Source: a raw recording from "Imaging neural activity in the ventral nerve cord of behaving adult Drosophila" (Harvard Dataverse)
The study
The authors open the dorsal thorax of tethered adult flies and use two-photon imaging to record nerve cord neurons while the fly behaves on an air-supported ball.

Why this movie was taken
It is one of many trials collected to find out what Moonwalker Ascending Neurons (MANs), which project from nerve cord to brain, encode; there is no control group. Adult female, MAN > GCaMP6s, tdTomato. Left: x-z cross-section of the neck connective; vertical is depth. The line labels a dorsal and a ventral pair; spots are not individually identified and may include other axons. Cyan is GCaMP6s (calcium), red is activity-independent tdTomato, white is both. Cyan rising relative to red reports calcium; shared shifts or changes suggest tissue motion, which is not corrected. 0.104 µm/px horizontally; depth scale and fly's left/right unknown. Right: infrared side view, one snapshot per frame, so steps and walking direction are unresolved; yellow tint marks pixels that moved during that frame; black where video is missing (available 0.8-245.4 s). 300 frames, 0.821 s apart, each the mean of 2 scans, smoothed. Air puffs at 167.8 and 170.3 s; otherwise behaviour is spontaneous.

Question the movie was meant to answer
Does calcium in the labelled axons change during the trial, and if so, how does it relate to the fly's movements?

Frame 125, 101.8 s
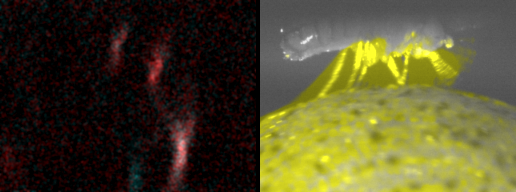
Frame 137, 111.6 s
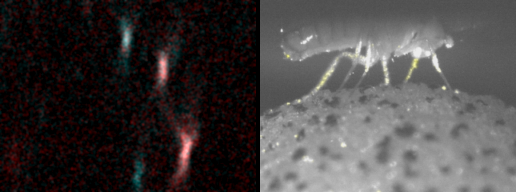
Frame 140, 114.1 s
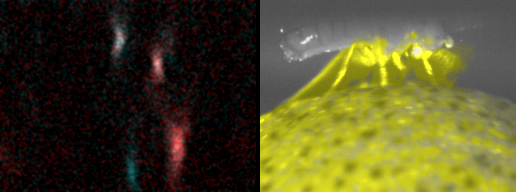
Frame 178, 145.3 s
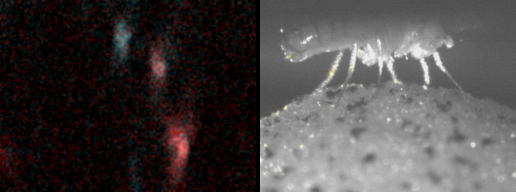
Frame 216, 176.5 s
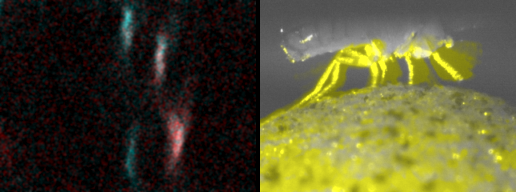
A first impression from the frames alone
Dorsal axon calcium rises in steps that match abdominal tip movement rather than leg movement. Seen: both axons turn GCaMP6s-rich together in large steps (for example near 79, 104, 139, 177, 202, 218 and 244 s), each with abdomen tip movement in the same or preceding frame. Vigorous leg and ball movement with a quiet abdomen leaves them tdTomato-dominated (20.5, 27.9, 133.0 and 174.8 s). The notes measured a correlation of dorsal gain with abdominal movement of 0.61, against 0.24 for leg movement, and 0.59 in another trial from this fly. A second fly was inconclusive. Because tdTomato is not lost, the rise is not simply focus. Inference: these ascending axons report abdominal bending, or a whole-body push that includes it. The original study or later MAN work may already describe part of this.

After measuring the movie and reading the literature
Fly nerve fibres brighten when the abdomen jerks
In two trials of one fly, calcium jumps in a pair of nerve fibres running to the brain nearly always came with movement of the abdomen (30 of 31 large jumps), more tightly than with leg movement; in the few moments when the abdomen moved while the legs rested (4 bouts, two flies) there was no jump, which hints at a whole-body push rather than abdominal bending, but that cause was not tested.

Two things were not tested: whether the fly was pushing on the ball, and whether bending the abdomen alone drives these neurons. What follows is correlation in two flies.

Moonwalker ascending neurons run from the fly's nerve cord to its brain. The first reader noticed that the two shallow axons become calcium-rich when the abdomen moves, not merely when the legs do. That holds. Every large rise in this trial (12 of 12) came with strong abdominal movement, against 36% expected by chance, and 18 of 19 did in a second trial of the same fly. Among ball-moving frames the abdomen predicts the rise (r=0.75) and the forelegs do not (-0.08). A second fly shows a weaker link: 6 of 7 and 12 of 21 rises, with almost no power to predict held-out data. Tissue movement is unlikely, because the inactive red marker does not follow the signal and a deeper axon in the same image responds less. Averaging two scans and one video snapshot per frame blurs timing but cannot create rises that appear in only one colour. It does prevent saying which comes first.

The contrast with legs needs narrowing. How much the legs move predicts poorly, but a fuller description of leg posture and motion predicts as well as the belly, and the abdomen then adds only 0.07 and 0.04 in variance explained in the two trials of this fly, above chance yet small.

Does the signal mean abdominal bending? In 4 bouts the abdomen moved while legs and ball were still, and none showed a rise, against 74 of 104 bouts with the ball moving. This points away from bending alone, but it is thin: three of the four fell while calcium was still decaying, one was not matched for size, single trials are marginal or not significant, and resting bends may be gentler. Air puffs do not help: 2 of 10 in the second fly were followed by rises, within that trial's background, and the fly was mostly walking.

The source paper offers the likeliest account. It reports that dMAN events accompany rapid ball rotations when the fly extends all six legs and pushes down, and a later screen again found pushing for these neurons. An abdominal jerk could be part of that push or a by-product; I infer this and put it at about 60%.

What is new is modest: abdominal movement accompanies dMAN events closely in one fly and loosely in another. I did not find it in the passages read of the two papers opened. The 30 frames-per-second video with ball-sensor traces, if analysed together, could tell whether the abdomen adds anything beyond the push.

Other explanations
1. Abdominal bending itself is reported (about 18%). FOR: graded rise with belly movement in moving frames (0.01, 0.10, 0.32, 1.69, 2.1 across tint bins); abdomen outperforms coarse leg measures. AGAINST: 0 of 4 resting bouts, 9 frames. Weaknesses of that evidence: within single trials and at this threshold it is at best marginal (p=0.05 in 1827, 0.31 in main, 1.0 in fly1_1625); with tip boxes only 1 or 2 resting bouts per fly-2 trial remain; in the three fly-2 bouts calcium was already at 0.29-0.45 of maximum and falling; tint measures area, not force or speed; the fly-1 bout was not amplitude-matched (0.195 against 0.104).
2. A conjunction: the abdomen is actively recruited within effortful posture and both are signalled (about 17%). Not separable here.
3. Passive displacement of the abdomen or dangling tip (about 3%). Puffs are mixed: in fly 1, 2 of 10 (69.8 and 147.5 s, both in fly1_1620) had rises above 0.15 and 8 did not; in that trial 29% of all frames exceed 0.15, so this is not above background. Main-trial puffs 0 of 2. The fly was also walking at most puffs, so this is not a clean passive test.
4. Tissue motion or focus (about 2%): contradicted by tdTomato and the deep axon.

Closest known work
PMC6197219 (opened): same dataset; dMAN synchrony and push-down events. Left as new: the abdominal movement accompanying the events. PMC10076225 (opened): ascending-neuron screen; for MANs 'more prominent expected encoding of pushing and backward walking as well as weaker encoding of forward walking'. It estimates abdomen pose and classifies abdominal grooming; I found no abdominal bend result for MANs in the passages read, and its supplementary per-line plots were not seen. PMC9411199, PMC7710706, PMC12222017: seen in search lists only, not opened.

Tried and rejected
Ball-edge height as a push measure: correlations near zero, no use. Abdomen-tip box in fly 1: catches a dangling appendage; with it only 1 of 7 and 4 of 20 rises matched a burst, with the belly box 6 of 7 and 12 of 21. Head and proboscis boxes: r mostly 0.3 or less, contaminated by forelegs. Order of abdomen and calcium: lag 0 and +1 nearly equal, unresolved at 0.82 s. Air puffs as a passive bend test: withdrawn as evidence, mixed result while the fly walked.

